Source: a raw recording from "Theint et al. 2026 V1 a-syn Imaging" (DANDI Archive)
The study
Lewy body dementias involve alpha-synuclein aggregates in cortical neurons and impaired visual perception. Thy1-jRGECO1a mice were injected in primary visual cortex (V1) with alpha-synuclein pre-formed fibrils, which seed aggregates, or a control solution, then imaged awake through a cranial window over the following months.

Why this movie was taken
It is one of many recordings of spontaneous or visually evoked activity, not chosen for its content. It shows upper-layer V1 of an awake, head-fixed mouse 2 months after injection; the file does not say which injection. jRGECO1a brightens when neurons and their processes fire; it does not report aggregates. Left: fluorescence. Right: the same field as dF/F above each pixel's 30th percentile, black 0% to white +104%; faint flickering grain is photon noise. By protocol, gratings in one of 8 directions appeared to the opposite eye for 1 s, with 3 s of gray between; onsets and directions are not in the file. The clip is an excerpt (raw frames 318-917 of 1500, 10 Hz, 4 averaged): 150 frames, 0.4 s apart, 0-59.6 s, 1.1 µm pixels. Frames are rigidly aligned, but motion in depth remains; bleaching is uncorrected.

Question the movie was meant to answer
Which cells and processes change in fluorescence during grating viewing, when, and how strongly?

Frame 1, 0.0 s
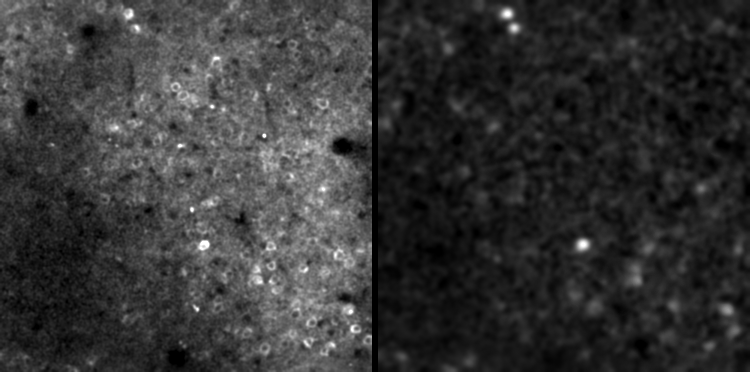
Upper-layer V1 is sparsely active at this moment: most excitatory neurons sit near baseline while three are strongly calcium-loaded. Thy1 drives jRGECO1a mainly in pyramidal neurons. Their somata appear as rings because the indicator fills the cytoplasm and largely spares the nucleus, and the haze between them is neuropil, the unresolved dendrites and axons. The larger dark round gaps are probably blood vessels, which carry no indicator.

When a neuron spikes, voltage-gated channels admit calcium, jRGECO1a binds it and brightens, and the signal then decays over roughly a second, outlasting the spikes. V1 pyramidal cells typically prefer particular grating orientations or directions, so each grating should recruit only a subset, on top of spontaneous and running- or arousal-linked firing. The recording tests which cells respond, in tissue where seeded alpha-synuclein may or may not be present.

In dF/F, two neighbouring somata near one edge of the field and one isolated soma lower down are far above baseline, and several cells in the cell-rich region beyond it are weakly raised. Their firing may have begun before the excerpt, and whether a grating drove it cannot be told. Some small, steady bright puncta show no matching dF/F, so they are probably indicator deposits rather than active cells.

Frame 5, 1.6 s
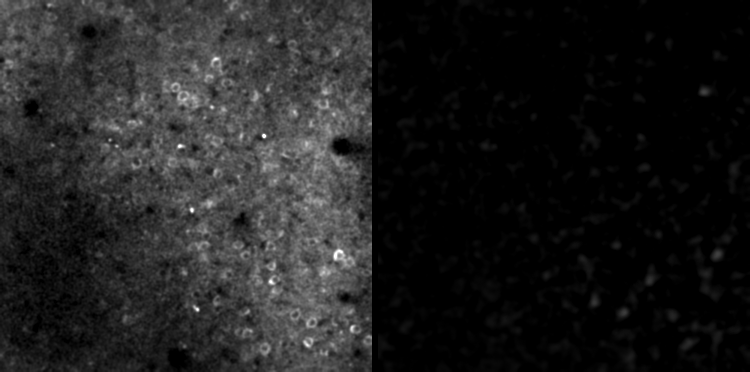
A new group of pyramidal neurons fires as the first three active cells go quiet. At 0.4 s a soma in the far corner of the cell-rich region rises to about twice its baseline and a second, nearer the middle, to nearly that, over a band of brighter neuropil with short streak-like processes. Both stay raised through 0.8 s, weaken at 1.2 s and are at baseline by 1.6 s, as spiking stops and calcium is extruded and unbinds from jRGECO1a. If the protocol's 4 s cycle ran from the start of the recording, a grating was on from about 0.2 to 1.2 s, so this is probably a visual response, although spontaneous co-firing could look the same.

The first three somata keep a third to a half of their rise after 0.4 s and about a fifth after 0.8 s. That is ordinary clearance, since jRGECO1a signals in V1 of Thy1 mice halve in roughly 0.11-0.18 s [PMC6181368]. By 1.6 s neuropil has dropped in steps to about 15% below its 0.4 s level, while the resting rings and steady puncta hardly change. Falling input to local dendrites and axons after the presumed grating therefore explains the field-wide dimming better than brain movement in depth.

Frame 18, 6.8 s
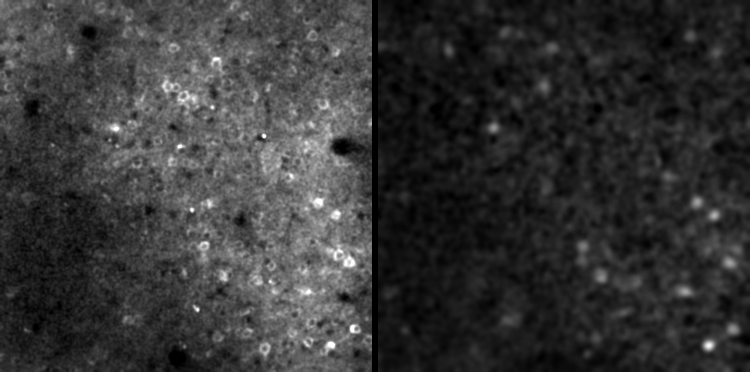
Small groups of pyramidal neurons take turns firing, with one abrupt episode at 4.4 s and broader recruitment at the end. Neuropil is lowest at 2.0 s and has recovered by 3.2 s, when one soma at the outer margin of the cell-rich region and another at the far edge of the field are heavily calcium-loaded. The first stays near +100% to 4.0 s while the second fades, so the first probably fired longer or again.

At 4.4 s two other somata in the cell-rich region jump to about +100% within one frame, hold at 4.8 s and drop by 5.2 s, together with a looser cluster that is still weakly raised then. By the count used before, a grating was on from about 4.2 to 5.2 s, so this group is the interval's best candidate for a visual response.

A scattered set elsewhere in the field, including a soma beside a large vessel, lights up at 5.6-6.0 s. Its brightest members are near baseline at 6.8 s, when roughly ten others are raised, mostly in the cell-rich region, over brighter neuropil. These later groups fall in the presumed gray interval, so spontaneous firing or rising arousal explains them more readily than tuning to a grating.

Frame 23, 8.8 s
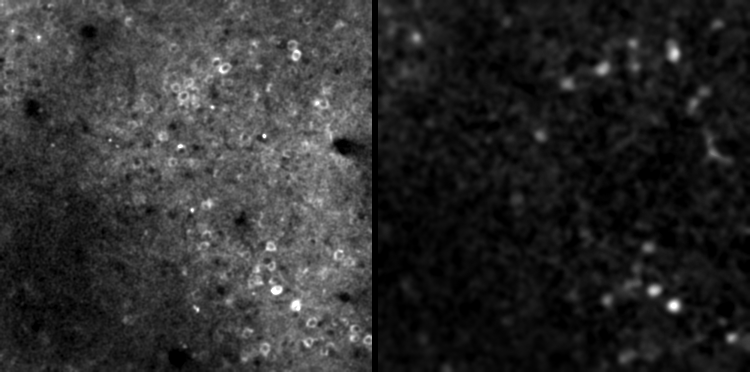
V1 activity builds through a broad rise in neuropil and scattered somata, then switches abruptly to a different, strongly firing group. Several cells raised at 6.8 s remain so at 7.2 s, and neuropil strengthens to 8.0 s, when more than twenty somata are raised, including strongly loaded ones near the large vessel and in the cell-rich region. This build-up falls in the presumed gray interval, so arousal or spontaneous input is the likelier drive.

By 8.4 s most of those cells have dimmed and a new set dominates: three somata in a row in the cell-rich region and a very bright adjacent pair in the opposite half of the field, with neuropil at its highest so far. By the same 4 s count a grating appeared at about 8.2 s, which makes a visual response the best reading. The exchange is fast but possible, because jRGECO1a signals halve in under 0.2 s in Thy1 mice [PMC6181368], and the resting rings and capillary do not shift with it.

Two of the row stay bright at 8.8 s while the third fades, so they probably fired longer. Neuropil has already dropped although active somata remain bright. A branched signal beside the vessel grows from 7.6 to 8.4 s and weakens at 8.8 s without a change in the vessel's outline, so it is probably an active dendrite.

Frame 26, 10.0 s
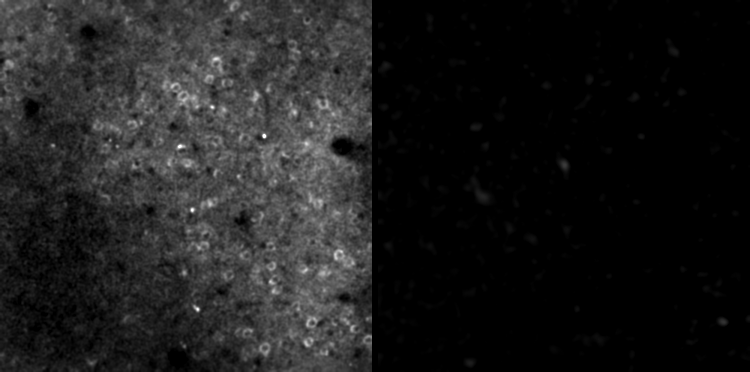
Firing subsides across this patch of V1 and leaves one of its quietest states so far, with almost every soma and the neuropil near or below the dF/F reference by 10.0 s. Most somata raised at 8.8 s, including one of the remaining pair in the row, have dimmed or vanished by 9.2 s. The other, in the cell-rich region, holds its full rise of about +130% to 9.2 s, keeps a third of it at 9.6 s and is at baseline by 10.0 s, as expected if it spiked throughout and then stopped. No new group replaces them.

Neuropil falls in even steps over the same 1.2 s, so input to local dendrites and axons wanes along with somatic firing. By the 4 s count a grating ended at about 9.2 s, and the quiet fits the start of the gray interval, with extrusion pumps clearing calcium. A dip in arousal could deepen it.

The tissue itself stays put: the thin capillary and the steady puncta look the same as when cells were firing, so movement in depth is not needed to explain the silence. The branched signal beside the large vessel fades in steps with the neuropil, which favours an active dendrite over displaced tissue.

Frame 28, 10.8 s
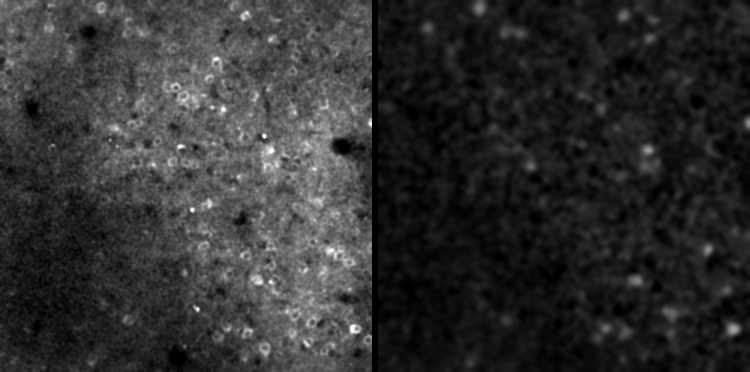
The V1 network leaves its quiet state: neuropil recovers first, then a scattered set of pyramidal neurons becomes moderately calcium-loaded. At 10.4 s dF/F rises faintly, first in the half away from the cell-rich region, with only a couple of somata near one edge standing out. By 10.8 s neuropil is stronger throughout and roughly ten somata are raised, mostly in the cell-rich region, including one near its corner and a neighbouring pair below the thin capillary.

Synaptic input reaching many local dendrites and axons, with only a minority of cells spiking enough to load their somata, would produce this sequence. It falls in the presumed gray interval, more than a second after the grating counted to end at 9.2 s, so ongoing cortical activity or rising arousal is a likelier drive than a grating, although a late response to the stimulus ending cannot be excluded.

The large vessel and capillary keep their contrast, and the brightest somata also brighten in raw fluorescence. That fits real firing better than refocusing, although single frames are too noisy to exclude very small movements.

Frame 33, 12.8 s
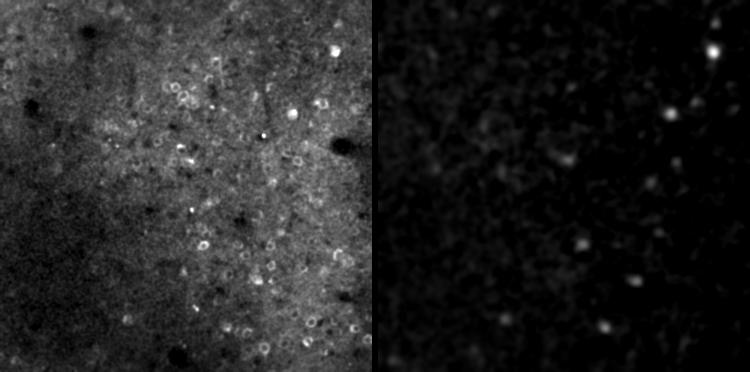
V1 keeps exchanging small groups of active pyramidal neurons, and by 12.8 s two somata are heavily calcium-loaded over weakened neuropil. The pair below the capillary fades by 11.2 s, a scattered set including several cell-rich-region somata rises at 11.6 s, and most of those dim by 12.0 s. One soma in that region stays raised nearly throughout and peaks at 12.4 s, which fits repeated spiking. A soma near the large vessel also brightens at 12.4 s, then fades as its neighbour toward the capillary strengthens and another, farther beyond it, becomes the brightest.

Those two also stand out in raw fluorescence as filled discs, fitting strong firing. By the 4 s count a grating came on at about 12.2 s, so the cells that rise from 12.4 to 12.8 s are candidates for visually driven neurons, whereas the 11.6 s set fired during presumed gray. Several cells reappear on alternate frames; jRGECO1a decays fast enough in these mice [PMC6181368] for that to be separate short bursts.

At 12.8 s neuropil falls to the reference in the cell-rich region while persisting across the opposite half, so input has probably dropped unevenly over this patch.

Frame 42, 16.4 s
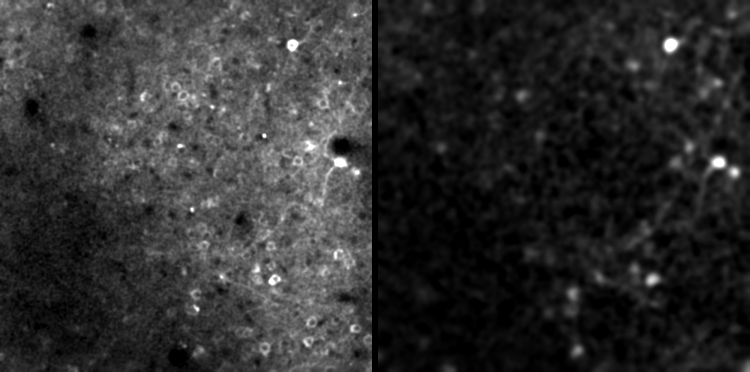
A new volley of strong firing breaks an otherwise subdued interval, and this time calcium probably fills dendrites as well as somata. Of the two somata dominant at 12.8 s, the brighter still fires at 13.2 s and both have faded by 13.6 s, when a neuron at the outer corner of the cell-rich region is heavily loaded; it declines by 14.4 s at a pace that fits calcium clearance. Across the field, one soma peaks at 14.0 s and another at 14.4 s. By 16.0 s only weak signals remain. These cells fire in presumed gray, so they are probably spontaneously active.

At 16.4 s one distant soma, two beside the large vessel and another in the cell-rich region become very bright within one frame, while thin processes, one apparently leaving a vessel-side soma, stand out in both fluorescence and dF/F. Back-propagating spikes that open dendritic calcium channels would explain this. By the 4 s count a grating appeared at about 16.2 s, so the volley is probably a visual response. The capillary keeps its contrast, which gives no sign of refocusing.

The branched signal beside the vessel returned weakly at 14.4 s with the vessel unchanged, which further favours an active dendrite.

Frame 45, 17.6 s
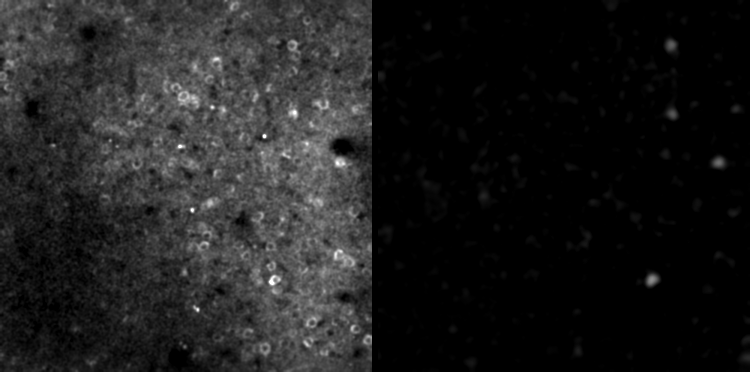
The volley ends and calcium clears from the few pyramidal neurons that fired hardest, over a V1 network that falls quiet again. The distant soma and the larger vessel-side soma stay heavily loaded at 16.8 s, then dim stepwise through 17.2 and 17.6 s. The distant soma drops by more than half in one step, as jRGECO1a should once spiking stops; the vessel-side soma declines more slowly, so it probably kept firing at a lower rate. Its smaller neighbour is already down by half at 16.8 s, so it probably fired less or stopped sooner.

The process leaving the vessel-side soma persists at 16.8 s, supporting an active dendrite, but has all but gone by 17.2 s while its soma remains bright. Thin dendrites can clear calcium faster because of their high surface-to-volume ratio, or spikes may have stopped invading it.

A third soma, well away from the vessel, peaks at 16.8 s and outlasts its neighbours, while another brightens only at 17.2 s. By the 4 s count the grating ended at about 17.2 s, so most of these cells faded during or just after it. Neuropil falls throughout while the resting structure stays in place, which points to waning input rather than movement.

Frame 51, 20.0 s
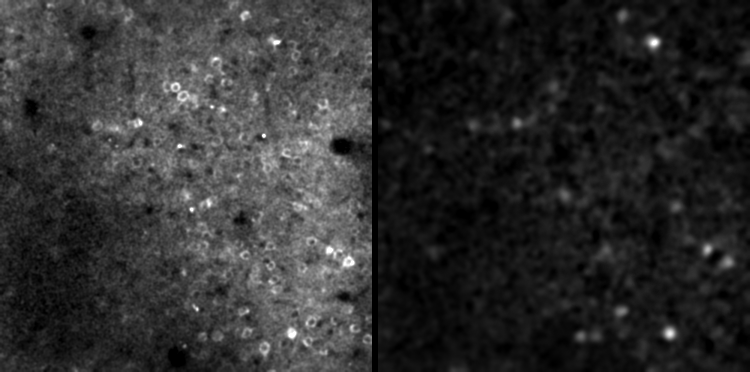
After another very quiet moment, the V1 network resumes firing, with neuropil returning before the strongest somatic signals. At 18.0 s the last loaded somata have cleared to traces and neuropil falls below reference, while resting rings and the capillary stay in focus, so this is a real trough in local activity. Neuropil recovers by 18.4 s, then a few pyramidal neurons rise at 18.8 s, including several at the corner of the cell-rich region.

One soma there strengthens from 18.8 to 19.2 s, holds at 19.6 s and dims by 20.0 s, as a short spike burst would produce. By 20.0 s two widely separated somata dominate as filled bright discs. Both were already rising at 19.6 s, the one beyond the capillary more strongly, so their firing was building.

By the 4 s count nearly all of this interval is gray, from the grating that ended at about 17.2 s to one due at about 20.2 s. The firing is therefore more likely spontaneous or arousal-linked than evoked, which shows that single V1 neurons load as heavily without a grating as with one.

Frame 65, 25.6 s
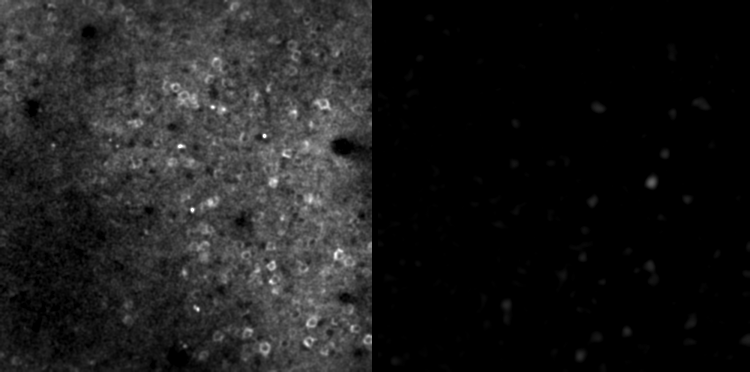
Two abrupt volleys, each about 4 s apart, punctuate sparse firing in V1 before the field falls almost dark. At 20.4 s the discs of 20.0 s have faded and two other somata jump to about +110%; one stays loaded to 21.2 s, while the other drops at once and fires again from 21.6 to 22.4 s. Another soma stands out at 22.0 s and one more at 22.8 s. A further cell strengthens from 22.8 to 23.6 s while a soma at the field's edge stays loaded.

At 24.4 s about twenty somata rise together over brighter neuropil, and several remain filled, very bright discs at 24.8 s. A thin process extends from the one nearer the large vessel; it is probably a dendrite loaded by back-propagating spikes. The 20.4 and 24.4 s onsets both follow presumed grating onsets, at about 20.2 and 24.2 s, whereas the cells active at 22-24 s fired in presumed gray. The two volleys recruit largely different neurons, as gratings of different direction should.

The leading somata weaken at 25.2 s and retain only traces by 25.6 s, when neuropil falls below reference. This stepwise decline fits calcium clearance and waning input, though a small movement in depth is not excluded.

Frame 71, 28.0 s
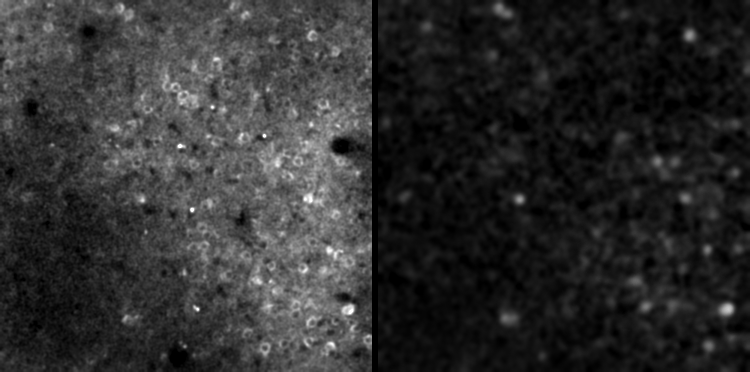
The V1 network passes through a lull of about a second, then rebuilds activity unevenly. The brightest soma left at 25.6 s fades through 26.0 s and is gone by 26.4 s, a stepwise decline that fits calcium clearance. Neuropil returns first on the side away from the cell-rich region, where one corner soma brightens at 26.4 s, and reaches the cell-rich region by 27.6 to 28.0 s. Input arriving at different times would produce that order.

Two neurons show firing most clearly. A soma at the field's edge is raised at 26.4 s, peaks at 27.2 s and is fading at 28.0 s. Another, beside a small vessel in the cell-rich region, builds from 27.2 s to a bright disc at 27.6 s and stays loaded at 28.0 s, probably through repeated spiking. By then roughly ten others are moderately active.

By the 4 s count this interval lies in the gray between gratings, so the recovery is probably spontaneous or arousal-linked. A similar slow return of neuropil preceded the 8.4 s volley, so V1 input can already be rising when the next grating arrives.

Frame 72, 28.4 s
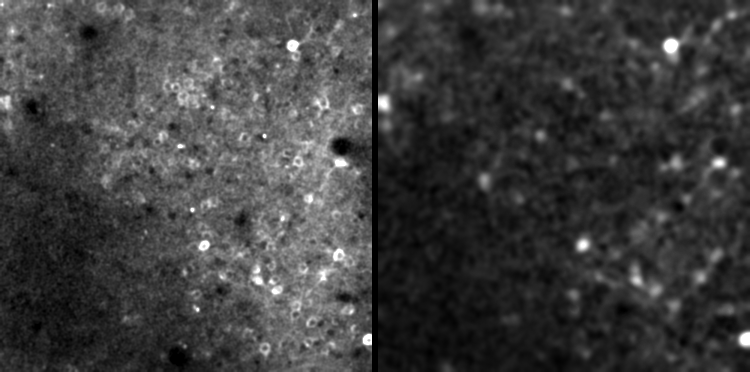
V1 produces its most vigorous volley so far in this clip, with nearly forty pyramidal neurons raised within 0.4 s over neuropil that rises across the field. Somata beyond the large vessel, against that vessel, in the cell-rich region and at two field edges are newly bright, the strongest at the top of the dF/F scale. jRGECO1a can rise this fast during a spike burst. By the 4 s count a grating appeared at about 28.2 s, so shared visual input probably synchronises these cells, on top of neuropil that was already climbing.

The brightest soma and the vessel-side soma also led the 16.4 s volley, and the brightest fired at 8.4 s too. Those volleys also followed presumed grating onsets, so both neurons may respond to several directions rather than one.

Calcium probably fills dendrites too: short processes leave the brightest soma and the vessel-side soma, and beaded or streak-like segments appear elsewhere, as back-propagating spikes would produce. The soma beside the small vessel, strongly loaded at 28.0 s, falls to less than half its rise, which is ordinary clearance for jRGECO1a once its spikes stop. It belongs to the earlier group rather than to this one.

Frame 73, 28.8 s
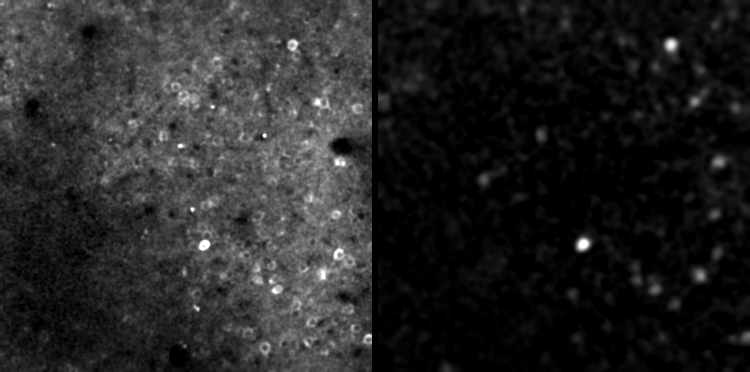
The volley breaks off almost at once, leaving one pyramidal neuron strongly calcium-loaded while most of its partners dim over neuropil that falls close to the dF/F reference. The soma standing apart from the denser cell cluster holds its rise at about +110%, so it probably kept spiking. The soma beyond the large vessel keeps about half its rise, and several cells in the cell-rich region remain weakly raised, as partial calcium clearance would leave them.

The soma at one field edge falls from the top of the scale to about a fifth of its rise. With a half-decay of 0.11-0.18 s in Thy1-jRGECO1a mice [PMC6181368], that is what 0.4 s without spikes should leave. As the soma beyond the vessel dims, its nucleus-sparing ring shows again where the disc had looked filled. The dendrite-like processes vanish, as thin branches clear calcium quickly. The resting structure holds its place, so movement in depth is not needed to explain this end.

By the 4 s count the grating was still on, until about 29.2 s. Most cells therefore answered its onset with a brief burst, and only one clearly sustained its firing.

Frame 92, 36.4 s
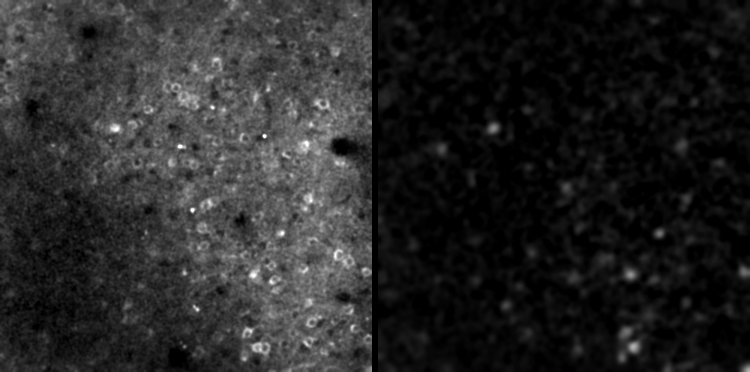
The V1 network falls quiet, answers twice with brief group recruitment, and the first answer repeats a pattern seen at the start of the clip. The soma that outlasted the volley clears by 30.0 s. At 31.2 s neuropil recovers faintly and three widely separated somata near the field's edges are raised, then all subside by 32.0 s. At 32.4 s neuropil jumps and many of the somata that fired at 0.4 s fire again, with the same band of active neuropil in the cell-rich region. By 32.8 s more than ten are moderately loaded. Thirty-two seconds is one pass through 8 directions at 4 s each, so the same grating very probably drove both episodes.

Activity has largely subsided by 34.0 s and neuropil reaches a deep trough at 34.8 s, although resting rings stay in focus. Neuropil returns at 35.6 s, before the grating counted to start at about 36.2 s, so part of the recovery is not visually driven.

At 36.4 s a soma and a cluster near the field's edge become active, including cells that fired at 4.4 s, again 32 s earlier. This supports the earlier counting of grating onsets and argues that these brief volleys are direction-specific visual responses.

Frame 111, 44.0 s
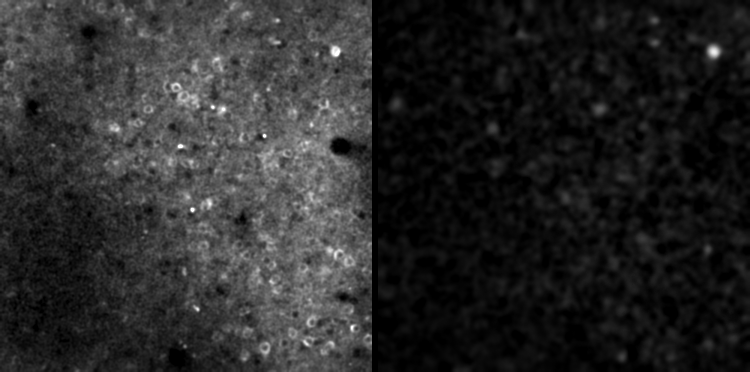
Visually driven groups and spontaneous firing alternate in V1, and the clearest grating response so far comes at 40.4 s. The cluster of 36.4 s is strongest at 36.8 s, with several of the cells active at 4.8 s, and mostly dims by 37.6 s. A soma at the field's edge is then heavily calcium-loaded through 38.4 s and weakens by 38.8 s, and one beyond the large vessel is bright at 38.4 s and again at 39.6 s. Both fire in presumed gray.

At 40.4 s most of the group last seen at 8.4 s returns: somata in the row in the cell-rich region and the adjacent pair in the opposite half. One row neuron even repeats its time course, staying above +100% for three frames and clearing in two. Repetition after exactly one 32 s pass through the directions identifies it as a grating-driven cell, and shows that its sudden fall is firing that stops, not tissue leaving focus.

Neuropil drops to one of the clip's lowest levels at 41.6 s, shortly after that grating, as it did around 10 s. From 42.4 s the soma beyond the vessel rises again and by 44.0 s it dominates as a filled disc, ahead of most of the next grating.

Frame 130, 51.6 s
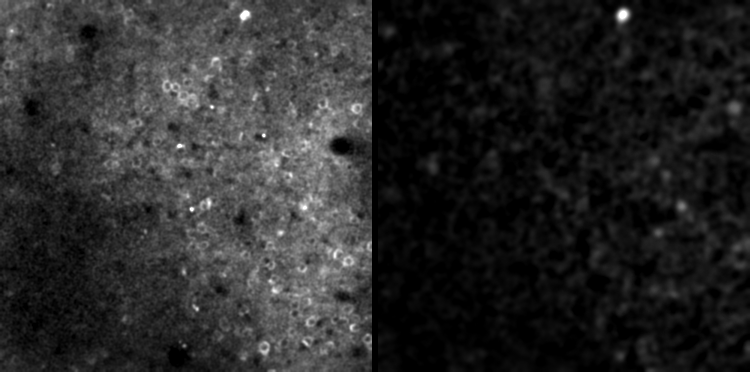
Two grating responses repeat earlier ones here, with a large spontaneous volley between them. At 44.4 s, just after the grating counted to start at about 44.2 s, the soma beyond the large vessel is brightest and roughly ten others join it. It and a few others also fired at 12.4-13.2 s, one 32 s pass earlier, though this time its firing had begun before the grating. It has faded by 45.6 s, while a soma in a corner remains bright.

By 46.4 s about fifteen different neurons are strongly raised, several above +100%, including a loose cluster far from the vessel, and neuropil rises across the field. This comes in the middle of the gray interval and matches nothing at 14.4 s, so shared ongoing input or arousal is the likely cause. By 48.0 s mostly traces remain.

At 48.4 s the four somata that led the 16.4 s volley fire again, two of them against the large vessel, and the same dendrite-like process reappears. The distant soma and the larger vessel-side soma stay loaded to 49.2 s. Neuropil stays low, so a grating can recruit its preferred cells without the broad rise seen the first time. By 51.6 s neuropil has partly recovered and one soma near the field's edge dominates.

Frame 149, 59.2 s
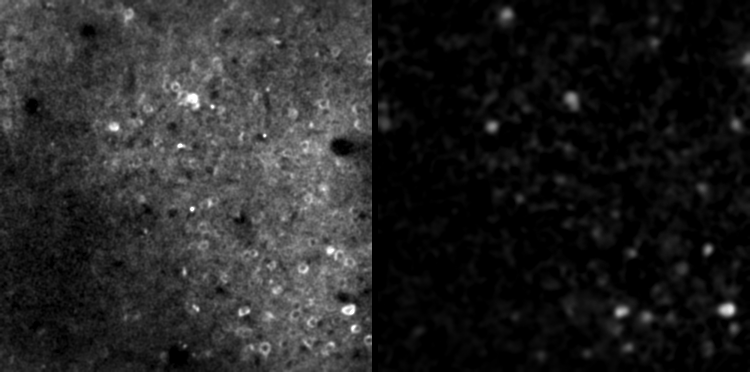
V1 repeats two more grating responses, the second one of its strongest volleys, before activity passes to other pyramidal neurons. The cell dominating at 51.6 s weakens at 52.0 s. At 52.4 s a soma at the field's edge jumps above +100% and stays loaded at 52.8 s, as it did at 20.4-20.8 s, one 32 s pass earlier. By 54.0 s dF/F is nearly dark although resting rings remain sharp, so reduced firing and input explain the quiet.

Weak signals return at 55.2 s, and one soma deep in the cell-rich region bursts at 56.0 s. At 56.4 s some thirty somata are raised over brighter neuropil, just after a grating counted to start at about 56.2 s. About two thirds of the cells in the 24.4 s volley take part again. A thin process rises from the same soma near the large vessel, which supports a dendrite filled by that neuron's back-propagating spikes.

At 58.0 s neuropil is raised again while a row of three somata dominates. One stays bright at 59.2 s while its partners fade, suggesting longer firing. The soma deep in the cell-rich region is raised at 58.0 s and much brighter at 59.2 s as neuropil falls, so local spiking need not track overall input. These last cells fire in presumed gray.

